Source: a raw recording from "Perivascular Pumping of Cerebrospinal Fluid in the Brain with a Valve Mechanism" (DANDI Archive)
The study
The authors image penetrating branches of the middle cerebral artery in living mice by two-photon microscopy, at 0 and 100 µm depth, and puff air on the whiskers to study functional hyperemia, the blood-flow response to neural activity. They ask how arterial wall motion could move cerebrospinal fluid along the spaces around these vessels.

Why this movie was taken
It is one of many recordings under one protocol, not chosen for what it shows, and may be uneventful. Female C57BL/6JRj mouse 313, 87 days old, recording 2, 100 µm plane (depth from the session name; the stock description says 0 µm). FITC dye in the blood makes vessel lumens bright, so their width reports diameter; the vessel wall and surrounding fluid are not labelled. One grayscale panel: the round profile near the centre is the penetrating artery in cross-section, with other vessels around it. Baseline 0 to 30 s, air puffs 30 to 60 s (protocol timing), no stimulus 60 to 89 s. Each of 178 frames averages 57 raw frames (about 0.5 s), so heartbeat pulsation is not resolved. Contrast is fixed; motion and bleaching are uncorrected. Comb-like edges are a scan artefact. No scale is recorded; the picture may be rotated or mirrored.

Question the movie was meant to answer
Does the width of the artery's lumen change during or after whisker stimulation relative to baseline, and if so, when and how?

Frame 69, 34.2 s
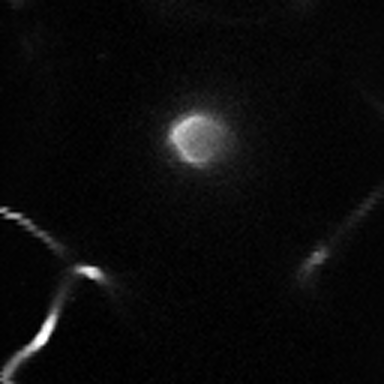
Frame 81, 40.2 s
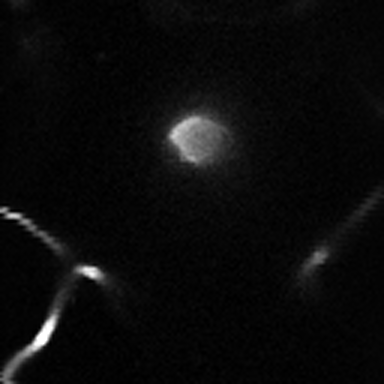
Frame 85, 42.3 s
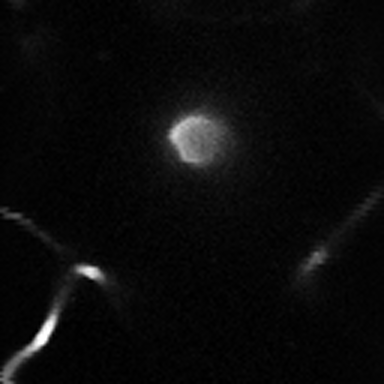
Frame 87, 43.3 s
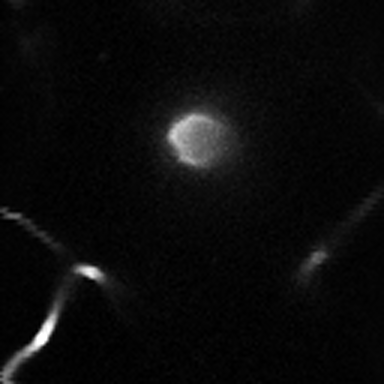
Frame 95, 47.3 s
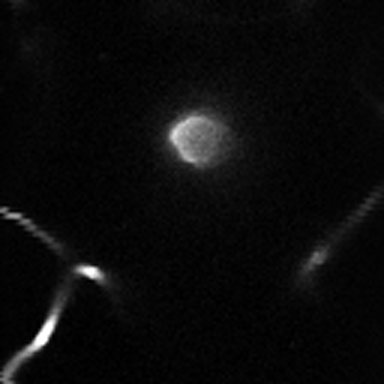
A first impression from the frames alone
Three separate dilations during one scheduled puff train, the second larger than the first. Seen, using my notes' measurements: mean diameter rises to about 14, 18 and 15% above the quiet 19-30 s baseline. The peaks fall near 35, 44 and 54-55 s, with partial narrowing to about 4-7% between them. No comparable wave occurs in the quiet baseline or in the 29 s after the puffs. Established: arterioles show slow spontaneous vasomotion, and sustained puffs can give early and late phases of dilation. Inference: the puffs may have entrained or enabled a smooth-muscle oscillator with a period near 10 s, or repeated bouts of arousal or whisking may have occurred. Repeated waves would displace perivascular fluid several times per stimulus, not once. Other recordings under this protocol had later rises at different times or none, so this may be specific to the trial.

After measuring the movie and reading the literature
Artery widens three times during one puff train
In one mouse recording, a brain artery widened abruptly and partly narrowed three times at uneven intervals while the whiskers were scheduled to be puffed with air for 30 seconds; what triggered the second and third widenings was not recorded.

What triggered the later waves cannot be tested: neither behaviour nor individual puff times are in the record. What the artery did is clear. During one scheduled 30 s puff train it widened three times, to 13, 16 and 15% above the quiet baseline near 35, 44 and 54 s, narrowing to about 4% between, against frame noise below 1%. Three width measures agree, and all sides of the lumen move outward. A sharp tissue jitter at 15 s leaves the width unchanged. Averaging cannot create the waves: heartbeat or breathing that aliased to this slow band would keep at most 8% of its size.

Two details change. The second wave is higher in level only; its rise is smaller than the first (10 against 13%), because it begins before the first has decayed. And the recording opens with a 7-8% rise and ends 5-6% dilated, so the artery is steady only in the named baseline.

Of five other recordings, none has three puff-period rises of 6% or more, three have at least two, and two have one. So repeats appear in four of six recordings, from two of four mice; three of those four come from one mouse. Leaving out the first response, five of eight rises of at least 6% fall within the puffs. This is not a secure excess (p=0.06 against baseline plus recovery, 0.27 against recovery alone).

Do they form a rhythm? In four of four multi-wave recordings three discrete transients fit better than a transient plus a fixed rhythm, but in this movie the margin is small, and intervals range from 6.5 to 21 s. An irregular oscillator was not tested. Slow-band power rises in the puff window, even without the first wave, in five of six recordings, which suits either reading.

My best reading, about 55%, is bouts of arousal, whisking or movement added to the evoked response. Against it, image motion does not consistently precede the waves, and the clearest jitter evoked none. An oscillator (18%) and uneven puff delivery (18%) stay open.

The nearest paper opened, PMC9780254, uses 30 s whisker puffs and reports a two-phase average dilation with running at onset and offset. Separate near-return waves in single trials are what remains, as a new case of a known kind. The source paper (PMC10509587) and its companion could not be opened.

Averaging trials could hide such repeats; fluid motion was not imaged. Whisker and pupil video with logged puff times would decide.

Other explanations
1. Smooth-muscle oscillator near 0.1 Hz enabled by the puffs, about 18%. For: with the first wave excluded, band power exceeds baseline in 5 of 6 recordings, strongly in 4; this movie's fitted rhythm is 0.09 Hz and only slightly worse than transients. Against: uneven intervals, worse rhythm fit in 4 of 4, single wave in 2 of 6. Fixed-frequency rhythms were tested; an irregular or relaxation oscillator was not and remains open. Entrainment is untestable without puff times.
2. Uneven or grouped puff delivery, about 18%. For: only protocol timing is known; 3 of 3 mouse-313 recordings have a wave half-rising at 51.8-53.8 s. Against: other later waves do not share times; a fixed 10 s grouping fails in rec 8 (onsets 38.2 and 49.8 s).
3. Early neural plus late astrocyte-dependent phase, about 5%. For: bimodal average to 30 s puffs (PMC9780254). Against: that is a progressive rise, not three waves with near-return.
4. Motion, focus, threshold or aliasing artefact, about 1%.
Remaining 3%: unlisted systemic causes such as blood pressure or breathing, not measured.

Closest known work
Nearest, opened: PMC9780254. Same: 30 s whisker air puff, penetrating arterioles, two-photon; mice awake there, state not recorded here. Its average response is bimodal, smooth-muscle calcium falls twice (about 2.5 s and 20-30 s), and mice run at onset and offset. Left as new: separate near-return waves in single trials at irregular times, not described in the passages read.
PMC8802326 (opened): body motions and twitches drive robust dilations. Same kind of event; a methods guide, not a puff train.
PMC7556878 (opened): locomotion-evoked dilation about 20% and large spontaneous dilations; comparable amplitude, no puff train in the passages read.
PMC9941497 (opened): slow oscillations of penetrating arterioles in sleep and locomotion, mirrored in perivascular space size; different state and drive.
PMC12567072 (opened): functional hyperemia treated as about 0.1 Hz pumping in a valve model; no diameter data in the passages read.
PMC9010417 (opened): locomotion enlarges whisker-evoked responses; optical intrinsic signal, 2 s stimulus.
PMC11023696 (abstract only): vasomotion frequency-locked to a 0.25 Hz visual stimulus.

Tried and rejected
A check used an off-centre seed (y 165 instead of 139) and gave a false narrowing; redone in a check. A check failed on a syntax error; rerun as a check.
My first draft said five of six recordings rise in the first 5 s; the checked count is 4 of 6.
Strict rhythm: worse in 4 of 4 multi-wave recordings, but only slightly in this one.
'Second wave larger': true for level only.
Puff-specific excess of later waves: not significant.
Motion as trigger: no consistent jump before onsets; 0.5 s averaging limits this test.
Capillary dimming as a flow marker: the upper-left branch dims 36, 50 and 29% with the waves, but also about 40% after the jitter near 15 s without dilation; defocus cannot be separated from red-cell changes.
Core brightness falls with dilation in 5 of 6 recordings (r -0.25 to -0.78), which could slightly inflate adaptive-threshold widths; the fixed-threshold traces show the same waves.
Off response at puff end: 2 of 6 have a wave at 61.4 s, not this one.

